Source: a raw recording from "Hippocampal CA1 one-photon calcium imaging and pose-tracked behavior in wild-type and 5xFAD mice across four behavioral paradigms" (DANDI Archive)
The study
The authors imaged dorsal hippocampal CA1 in freely moving wild-type and 5xFAD (Alzheimer's model) mice in open fields and a contextual fear task, some after saline or the NMDA-receptor blocker MK-801. The collection was made for asking how CA1 cells represent place, movement, objects and context across days, genotypes and treatments.

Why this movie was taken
It is one recording of many, not chosen for what it shows. Mouse F01, a 12-month-old 5xFAD male, explores a round 98 cm arena on day 3 of 3, one day after MK-801 (0.3 mg/kg); no injection today. Virally expressed GCaMP6s brightens as calcium rises in active neurons; one-photon miniscope through a GRIN lens. Left: fluorescence, fixed contrast. Right: local rise above each pixel's 30th percentile, diffuse background removed, black 0 to white +90.3%; field-wide changes show only on the left. The 59.43 s clip starts 372 s into the session; 178 frames, each averaging 10 (about 0.34 s); pixels 2.12 µm. Motion-corrected by the authors; lossy compression leaves blocky texture. Behaviour is not in view: speed is mostly 1-4 cm/s, averaging 14 at 2-4 s and 9 at 54-56 s; rearing scored at 6.0-7.4, 49.8-52.2 and 57.1-58.4 s; by the wall 2.6-3.6 and 54.6-59.0 s.

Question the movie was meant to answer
Where and when does CA1 calcium change during exploration, and does it relate to movement, rearing or position?

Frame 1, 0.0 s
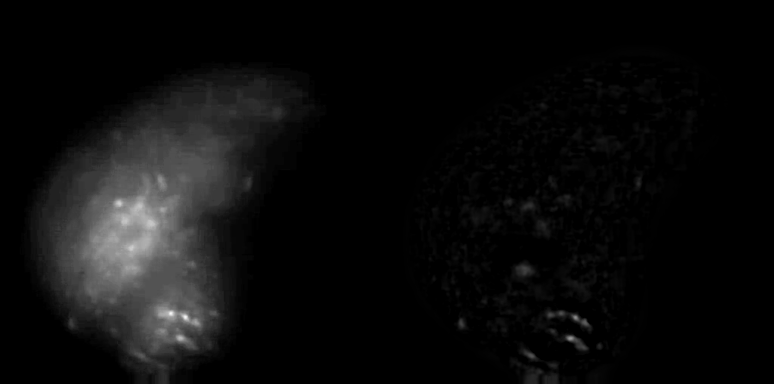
The tissue is the CA1 pyramidal layer of dorsal hippocampus, where excitatory cells sit among inhibitory interneurons and receive input from CA3 and entorhinal cortex. When a pyramidal cell fires a burst, calcium enters through voltage-gated channels and NMDA receptors, and GCaMP6s brightens within a few hundred milliseconds, then fades over a second or more, outlasting the spikes. In other work, many of these cells fire in particular places, and amyloid in 5xFAD mice disturbs CA1 activity. The recording asks whether calcium events here follow running, rearing or position. MK-801 was given yesterday and should be largely cleared, though lasting effects cannot be excluded.

At this moment the network looks mostly quiet. Soma-sized bright spots crowd one patch of the labelled tissue over a diffuse glow from neuropil and out-of-focus cells, but most show little rise above their own baseline, so their brightness probably reflects indicator expression or resting calcium rather than firing. One spot below the middle of the patch is modestly raised, perhaps a cell in a transient. The strongest rises are curved streaks along bright structures near the lens edge; a small tissue shift could produce these, so I would not yet call them activity.

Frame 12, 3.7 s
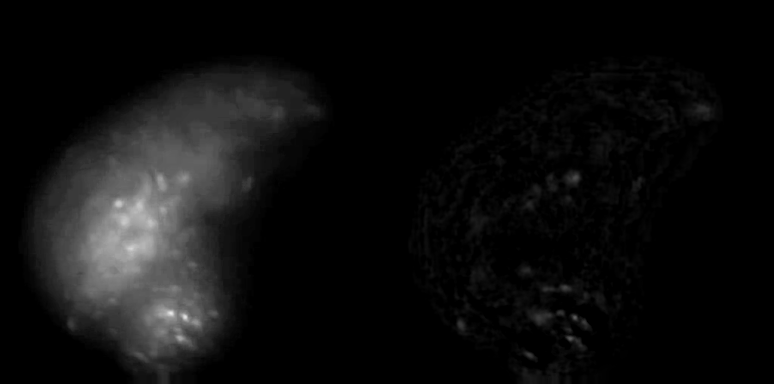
As the mouse runs along the wall, a CA1 cell switches on: between 3.0 and 3.7 s a compact, soma-sized spot appears just beside the elongated bright structure at the upper edge of the crowded patch, where there was only diffuse glow before. Its abrupt onset without matching movement of its neighbours fits calcium entry during a burst of spikes, probably in a pyramidal cell. A place-related drive is possible, but one event cannot separate position from speed.

The cell below the middle of the patch has meanwhile faded to about half its starting rise, slowly enough that a GCaMP6s transient ending is plausible. The diffuse glow is also brighter by 3.7 s, by nearly a fifth across the tissue; active neuropil and out-of-focus cells could cause this during running, as could a small focus or blood-volume change. A rise at the far tip of the tissue, from 3.0 s, sits at the illuminated border and is less certain. The curved streaks weaken and rearrange together, so tissue displacement remains likely there.

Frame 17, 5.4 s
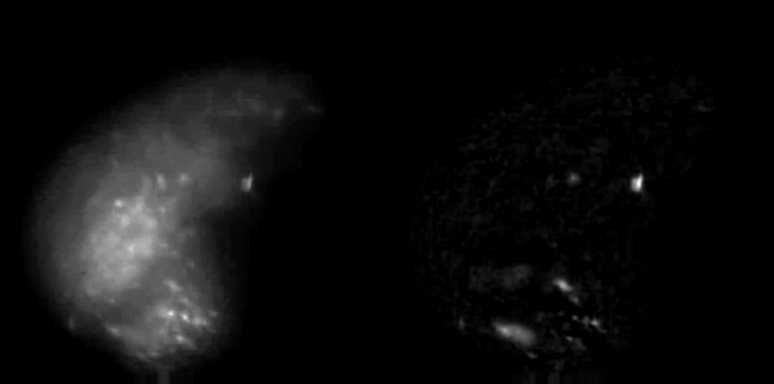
A second CA1 cell fires strongly as the mouse finishes its run. A dim cell at the inner border of the labelled tissue brightens in place between 3.7 and 4.0 s, peaks by 4.4 s and has lost less than a tenth of its rise by 5.4 s. This slow fall could mean that spiking continues, but it could equally be the slow decay of GCaMP6s after one strong burst, so the signal alone does not show sustained firing. The onset comes just as fast running ends and about two seconds before the rear scored at 6.0 s, so the rear did not trigger it. The cell by the elongated structure meanwhile fades gradually, supporting the transient reading.

Below the crowded patch, a streak and a broad elongated area strengthen together by 4.4 s, with a fainter band between them. They could be active cells or processes, but their shared step and rearranged neighbours leave tissue or focus shift more likely. The diffuse glow and the tip signal subside too, consistent with falling neuropil activity or a field-wide optical change after running.

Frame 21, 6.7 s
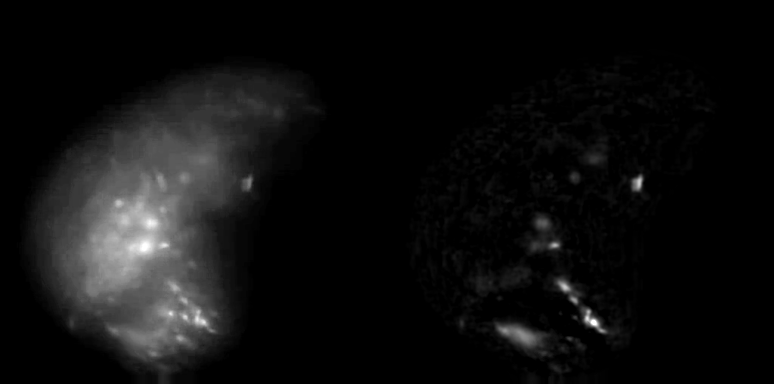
Several CA1 cells in the crowded patch switch on almost together as the mouse rears. A round soma on the patch's inner side, barely hinted at by 6.0 s, and a small compact spot nearby rise by 6.4 s; a larger bright soma between them follows by 6.7 s, when all three are strong. They brighten in place while most neighbours change little, which fits calcium entry during bursts, perhaps driven by shared input. A blurred rise above the first active cell joins by 6.7 s, probably a deeper cell out of focus. The timing suggests a link with rearing, but a single rear cannot separate posture from position or chance. The diffuse glow, which had dropped back after the run, also rises again by several per cent with the rear, so such glow is not tied to running alone.

The inner-border cell keeps up the slow fade it began at 4.4 s. The streak below the patch lengthens into a beaded line from 5.7 s, before the scored rear. A process filling with calcium could look like this, but adjacent spots dim and the elongated area slides the same way, so displacement or refocusing still seems likelier.

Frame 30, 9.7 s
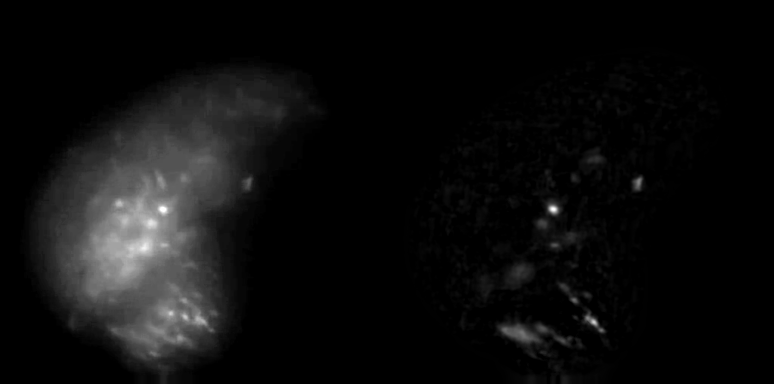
A further CA1 cell takes over as the brightest in the crowded patch just after the rear ends at 7.4 s. The cell, a dim soma on the patch's upper inner side, begins to rise at 7.7 s, is bright by 8.1 s, peaks near 8.7 s and is only slightly dimmer at 9.7 s. This fast rise and slow fall fit a strong burst, perhaps with some continued spiking. Faint lines reaching from the soma at 8.7 s may be proximal dendrites, but are near the noise.

The cells that rose during rearing fade over the same seconds, as does the inner-border cell, so activity passes between cells rather than rising everywhere. The new cell could follow a change in posture or place, but one event cannot tell. A blurred, probably deeper source beside the small compact spot also rises modestly from 9.1 s. The broad blur low in the patch strengthens by 9.7 s at the position raised when the clip began, so the same out-of-focus cell or group is probably active again.

The beaded streak dims largely in place, which keeps a calcium-filled process plausible, though the adjoining elongated area changes shape, so refocusing remains possible.

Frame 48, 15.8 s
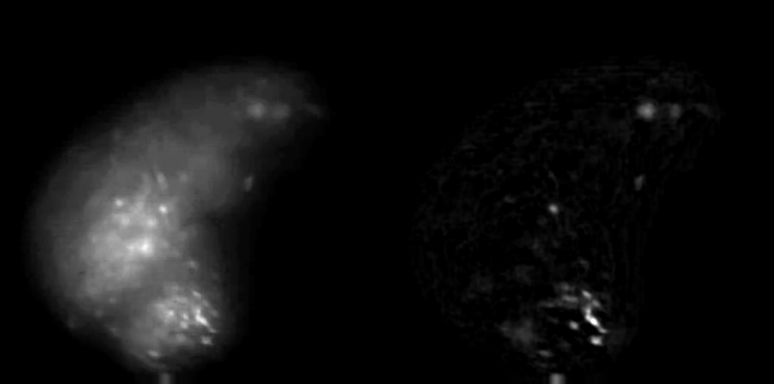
Activity moves between parts of CA1 while the mouse walks slowly, with no scored rear and away from the wall, so calcium events here need neither running nor rearing. In the crowded patch, the larger bright soma that joined the rear-time group fires again at 13.1 s, so that cell does not need a rear. The cell that fired after the rear dims gradually but is still raised at 15.8 s, having taken six to seven seconds to halve, as is the inner-border cell. Such a slow fall could reflect tapering spiking, slow indicator decay or slow calcium clearance in 5xFAD tissue, which cannot be separated here.

Below the crowded patch, two compact spots switch on between 12.8 and 14.1 s, then hold position and slowly dim, fitting transients in cells or processes. A thick streak brightens nearby by 15.8 s, close to the earlier beaded line; faint outlines across the tissue suggest a slight shift, so it remains ambiguous.

Near the far tip, two round, blurred spots rise together by 15.8 s, the outer about half as strong as the inner, probably co-active cells out of focus. The outermost tip had already brightened by 10.4 s and faded, and this repeat makes its earlier rise more credible as activity.

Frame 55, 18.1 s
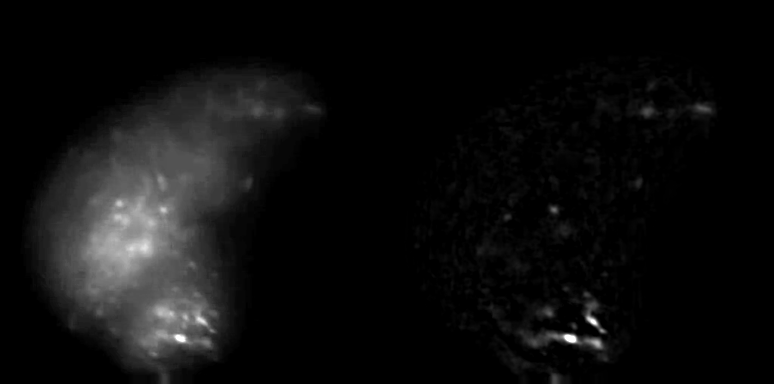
A new source near the lower lens edge becomes the strongest local rise while the mouse is still walking slowly. A faint band forms there at 16.5 s, and a compact spot within it brightens at 16.8 s, is very bright by 17.5 s and stays so at 18.1 s. The neighbouring thick streak keeps its position meanwhile, which makes a cell and its process filling with calcium more plausible than a simple sideways shift. However, a broad blur beside it sharpens into the band over the same second, so refocusing could contribute.

At the far tip, the two round spots fade in place as the outermost tip brightens from 16.8 s, its third rise. This is probably separate sources firing in turn, since a field-wide change should move them together.

In the crowded patch, a small soma on the outer side rises weakly by 17.5 s, and a blurred, probably deeper source near the post-rear cell rises and begins to fade. The post-rear cell itself keeps dimming slowly.

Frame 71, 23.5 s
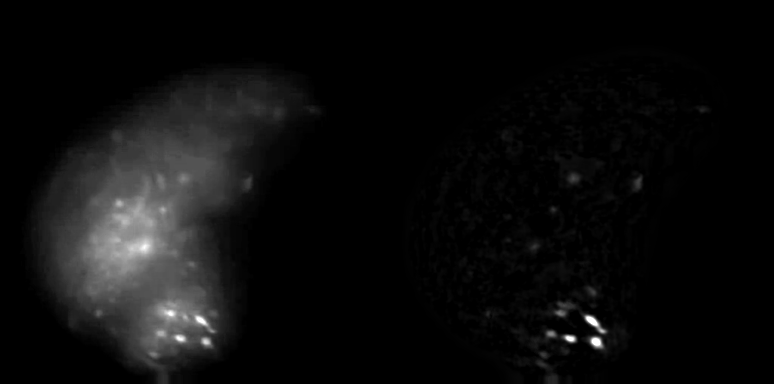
Several sources near the lower lens edge now follow separate time courses while the mouse walks slowly. The spot that led at 18.1 s stays near the top of the display range and has only begun to dim by 23.5 s, its neighbour at the band's inner end becomes compact by 20.8 s and is stronger at 23.5 s, and another at the outer end sharpens by 21.8 s, then dims. Different changes at fixed positions favour calcium in distinct cells or processes over displacement alone, but the blur between them shrinks as they sharpen, so refocusing probably adds to the effect.

The inner-border cell brightens again by 19.8 s, then slowly fades. This second event, without fast running or a scored rear, weakens any simple link between its firing and the end of a run.

The bright soma low in the crowded patch fires a third time, rising from baseline to about 20% by 21.8-22.2 s before dimming. A round spot above the patch appears at 22.5 s and fades slowly from its peak at 22.8 s. It lies exactly where the cell beside the elongated structure fired during the wall run, so that cell probably fires again, this time during slow walking. The post-rear cell and far tip keep fading.

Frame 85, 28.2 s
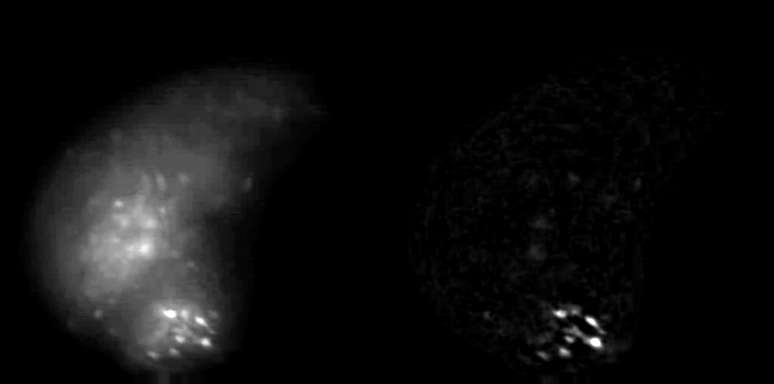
A soma on the inner side of the crowded patch fires while the mouse walks slowly. It is absent at 25.2 s, clear by 25.9 s and slowly fading by 28.2 s, the fast rise and slow fall of a GCaMP6s transient. Its position matches that of the round soma active during rearing, so this is probably the same cell and rearing is not required for it to fire. The bright soma just below it flickers slightly brighter at 28.2 s, too weakly to call an event. The cell above the patch and the inner-border cell decay meanwhile.

Near the lower lens edge, the spot nearest the patch brightens sharply between 26.5 and 27.5 s, and a neighbour beside it follows by 28.2 s. The band's inner streak dims slightly over the same period, which supports separate calcium sources. Faint links also appear between the lower spots, perhaps processes filling with calcium, but their joint appearance with the reshaped spots leaves refocusing possible.

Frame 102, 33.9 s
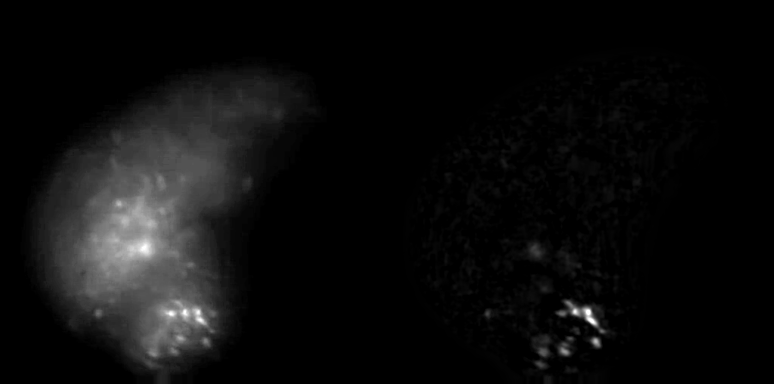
The bright soma low in the crowded patch fires while the mouse is still walking slowly, without a scored rear. The cell has faded almost to baseline by 31.9 s, rises clearly by 32.6 s and is dimmer at 33.9 s, fitting a burst and the start of GCaMP6s decay. This is its fourth clear event, after those near 6.7, 13.1 and 21.8 s; only the first fell in a rear, so its repeated bursts follow neither running nor rearing in any simple way. The soma above it fades throughout.

Near the lower lens edge, the spot nearest the patch weakens as its neighbour peaks at 29.2 s, while the strong spot at the band's inner end dims slowly in place, again suggesting separate sources. A broad blur on the outer side grows from 29.2 s, peaks near 30.9 s and declines, probably deeper cells or neuropil. The upper spots merge into a continuous arc from 30.2 s, perhaps through calcium-filled processes, but its reshaping at 32.9 and 33.9 s leaves slight tissue or focus shift possible.

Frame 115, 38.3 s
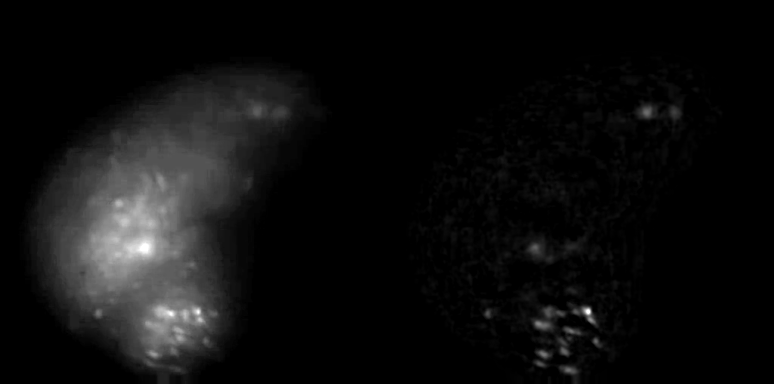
Separate parts of CA1 become active almost together at the end of this interval, with the mouse walking slowly and no rear scored. Between 37.6 and 38.3 s, two round, blurred spots near the far tip switch on, the bright soma low in the crowded patch brightens again after falling to under half its previous peak by 36.9 s, and a new spot appears on the outer side of the lower cluster. The tissue between them stays level, which argues against a field-wide change; shared input, perhaps a population burst, could recruit them, but one coincidence may be chance. The tip pair lies where the pair near 15 s did and rises with the same balance, the inner about twice the outer, so these probably out-of-focus sources repeatedly fire together.

Near the lower lens edge, the arc dims from 33.9 to 36.9 s before one spot within it brightens by 37.6 s, consistent with a separate burst. A streak below it emerges at 36.3 s as neighbouring shapes change, so slight refocusing remains possible there.

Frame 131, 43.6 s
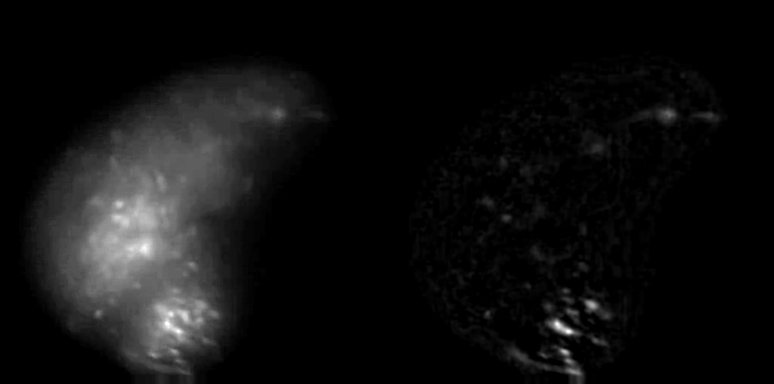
A lower-lens-edge source fires strongly while the mouse walks slowly, without a scored rear. A streak in the middle of the cluster brightens by 40.0 s, joins its neighbour into one bright strand by 41.0 s, and has shortened by 43.6 s. Two spots nearer the crowded patch switch on earlier, by 39.3 s, then fade as the strand grows, so they are probably separate sources. The isolated outer spot dims slowly in place, arguing against wholesale sideways movement. Calcium spreading into processes could join the strand, but a rim streak lengthens and cluster shapes change, so local refocusing may contribute.

The cells active together at 38.3 s decay to well under half by 42 s. At 42.6 s a third round source switches on alone near the tip, about 15 µm inward of the pair's outer member, while neither member rises to match. The tissue has moved by no more than about 2 µm, so this is probably another cell rather than the outer one displaced; thin lines on either side by 43.6 s could be processes or border motion. A blurred source between patch and tip rises with it. Two small spots on the patch's outer side rise weakly, from 40.0 and 41.3 s. The diffuse glow starts to climb over the last second.

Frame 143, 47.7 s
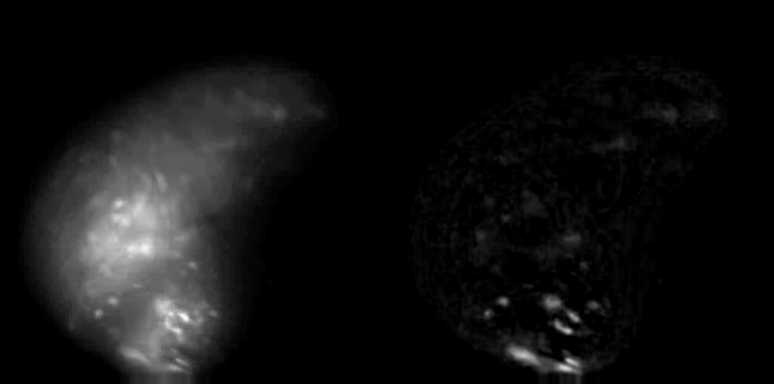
A round, soma-sized source on the side of the lower cluster nearest the crowded patch fires while the mouse walks slowly, well before the rear scored at 49.8 s. Barely visible at 43.6 s, it climbs over about two seconds to a peak near 45.7 s and has lost about a quarter of its rise by 47.7 s. Its blurred edge suggests a cell somewhat out of focus; the gradual climb suggests several bursts in succession, while the slow fall fits GCaMP6s decay. A compact cell beside the isolated outer spot switches on abruptly between 45.0 and 45.7 s, to a rise above 40%, and persists. A faint blurred source on the patch's inner side, where one rose after the first rear, returns at the same time.

The diffuse glow rises by about a sixth across the tissue near 44 s and partly falls back by 47 s, so population activity, focus or blood volume is changing without fast running or a scored rear.

The bright strand dims over the same seconds, while a neighbouring spot strengthens by 44.3 s and then fades. These separate time courses at nearly fixed positions favour distinct cells or processes. The rim source grows from 44.3 s and broadens at 47.7 s; deeper activity or refocusing could contribute.

The round tip source and its flanking lines fade in place, consistent with a transient ending, although the lines remain ambiguous.

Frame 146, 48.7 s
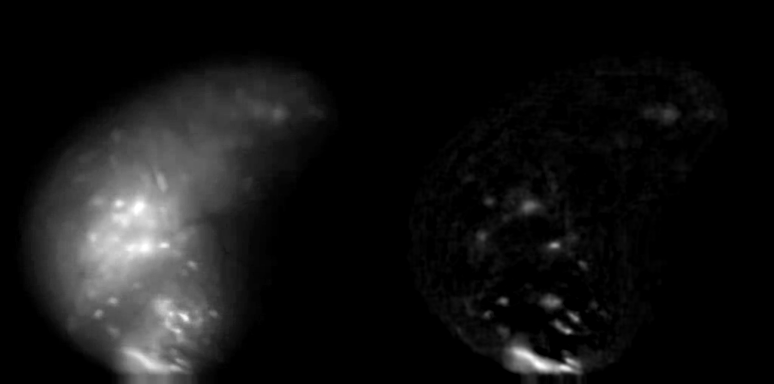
Several CA1 cells in the crowded patch become active about one to two seconds before the rear scored at 49.8 s, while the mouse still walks slowly. A soma in the upper part of the patch, some 50 µm from where the post-rear cell lay and so a different cell, brightens in place from 47.7 s and is strong by 48.7 s, fitting calcium building up during a burst. Two weaker spots on the outer side rise from about 48.3 s, and a compact spot at the patch's lower inner edge switches on abruptly at 48.7 s. That spot lies exactly where the small compact spot rose during the first rear, so one cell has probably fired around both rears. Such staggered onsets suggest separately timed bursts, perhaps with some shared input. They precede the scored rear, so the rear itself did not trigger them, although preparatory movement or position could contribute.

The diffuse glow now climbs steeply over the whole tissue, by more than in either the first run or the first rear, although the mouse is slow. Widespread neuropil activity could do this, but so could focus or blood volume. The rim source intensifies into a continuous curved streak while the lower-cluster sources fade slightly, so deeper calcium and refocusing at the lens edge remain hard to separate. The round tip source strengthens modestly again, probably renewed activity.

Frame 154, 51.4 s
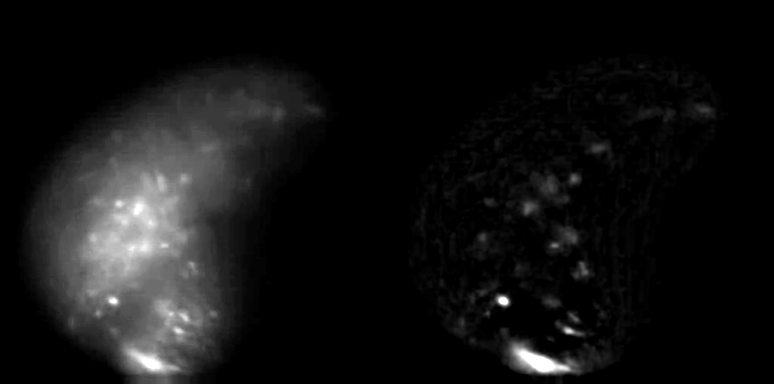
A small cell-like source on the outer side of the lower cluster fires strongly just before the mouse rears. Already raised since its first step near 45.5 s and slowly fading, it steps up again from 49.0 s and by 49.7 s exceeds the display range, where it remains at 51.4 s. Because the signal is clipped, any decay is hidden and sustained firing cannot be claimed, but the second onset clearly precedes the scored rear. Faint lines beside it by 49.7 s may be processes, but are near the noise.

As the rear proceeds, more CA1 sources join along the crowded patch's inner side. The blurred, probably deeper source beside the compact spot, faintly raised since 45.3 s, strengthens from 49.7 s. By 50.4 s the cell beside the elongated structure, which had fired during the wall run and again near 22.5 s, fires a third time, with the blurred source toward the tip; a split spot below the patch joins by 50.7 s and a broad blur by the elongated structure from 51.0 s. These staggered onsets suggest a shared change in input rather than one synchronous burst. The diffuse glow is at its highest over the same seconds, so a change of focus could help reveal blurred cells. The earlier upper-patch soma and compact spot fade.

The outermost tip rises as the round tip source fades, again separate. The broader rim source remains ambiguous.

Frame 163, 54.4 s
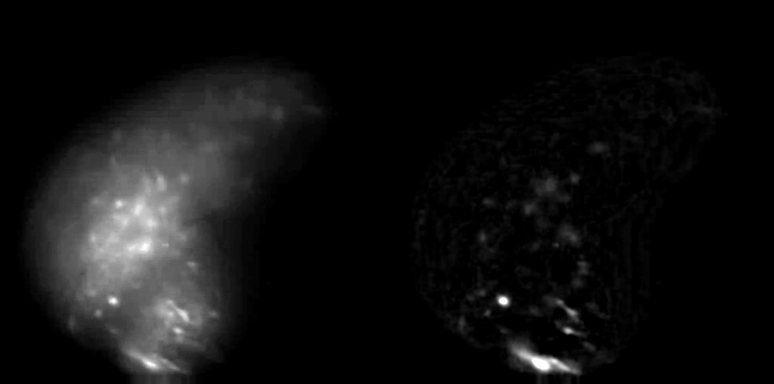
The CA1 sources recruited around the rear wind down after it ends at 52.2 s, while the mouse has yet to reach the wall. Along the crowded patch's inner side, the compact spot, the small cell above the patch, the split spot below and the outermost tip fade in place, most losing about half their rise in three to four seconds; the blurred source beside the compact spot fades more slowly and the broad blur by the elongated structure stays raised. That pace fits GCaMP6s decay after spiking slackens. The low patch soma fires once more: it steps from baseline at 52.7 s, peaks near 53.1 s at a little over half its largest rise and fades within two to three seconds. The diffuse glow jumps briefly at the same moment, so a focus change may contribute, then keeps falling.

The outer lower cell still exceeds the display range in local rise at 54.4 s, nearly five seconds after its second step. Its activity therefore outlasts the rear as calcium signal, but clipping prevents telling slow decay from continued spiking.

In the lower cluster, a spot lengthens into a slanting streak by 53.4 s. Calcium in a process could do this, but the rim source narrows and splits at the same time, so refocusing or tissue displacement looks likelier there.

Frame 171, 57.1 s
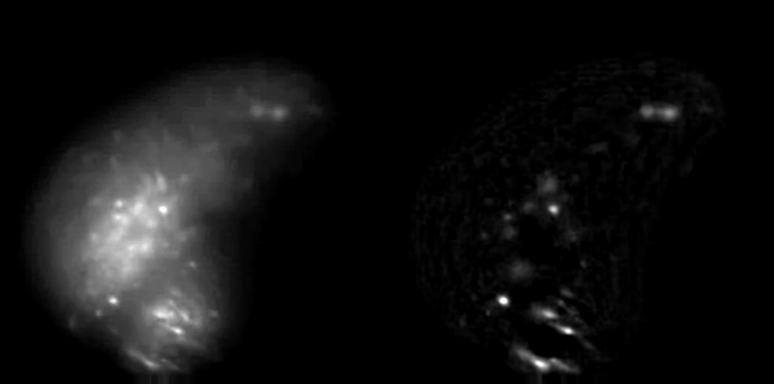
CA1 cells become active again as the mouse runs to and along the wall. A soma on the crowded patch's upper inner side switches on at 54.7 s, is bright by 55.4 s and slowly dims by 57.1 s, fitting a burst followed by GCaMP6s decay. It lies where the post-rear cell did, so that cell probably fires both after a rear and during a run. The diffuse glow, still falling from its peak around the second rear, shows no clear field-wide rise here, only a small bump in the patch near 56 s, so this run does not repeat the brightening of the first and a running-linked neuropil signal is not supported.

The round, blurred tip pair fires together by 55.7 s, its third joint event. The third tip source, which fired alone at 42.6 s just inward of the outer member, then brightens by 56.7 s and overtakes the inner one by 57.1 s, so at least two cells are active here. Because the earlier joint events came during slow walking, running is not required.

Two weak outer-side spots follow by 56.1 s, then the broad, probably deeper source low in the patch seen at the start and after the first rear. All begin before or right at the rear scored from 57.1 s. The outer lower cell stays clipped. Lower-cluster spots strengthen and broaden as the slanting streak and rim source fade; refocusing remains possible there.

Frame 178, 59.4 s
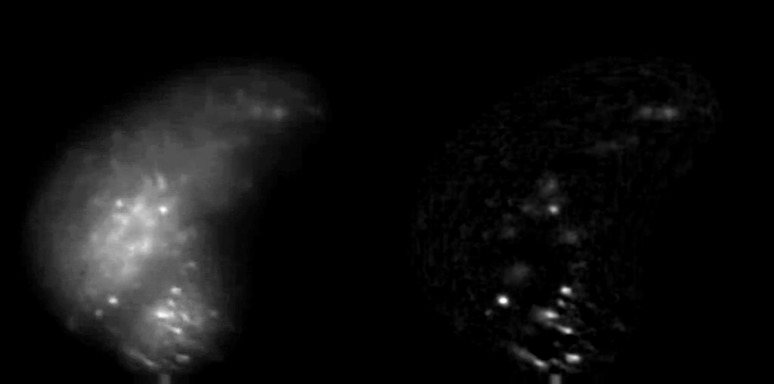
CA1 activity is mostly winding down after the run, as the mouse rears and then settles by the wall. The tip sources fade in place to about half over two to three seconds, the upper inner soma dims more slowly, the weak outer-side spots fade at differing rates, and the diffuse glow eases; this fits GCaMP6s decay as spiking slackens. The outer lower cell is still near the top of the display range nearly ten seconds after its second step, but in the raw fluorescence it is already falling, so slow decay may explain its persistence without continued firing. The blurred, probably deeper source on the patch's inner side rises modestly from 57.8 s.

In the lower cluster, a faint streak nearest the patch becomes a bright, compact spot by 58.4 s, with a smaller neighbour, then begins to dim by 59.4 s. A cell firing during the rear could do this, but other streaks shorten, the rim source is partly replaced by a new spot, and a signal appears at the image edge, so tissue displacement is a strong alternative.

Across the clip, the same cells fired in different behavioural states, so none needed one particular trigger, although onsets were denser around the rears than elsewhere.

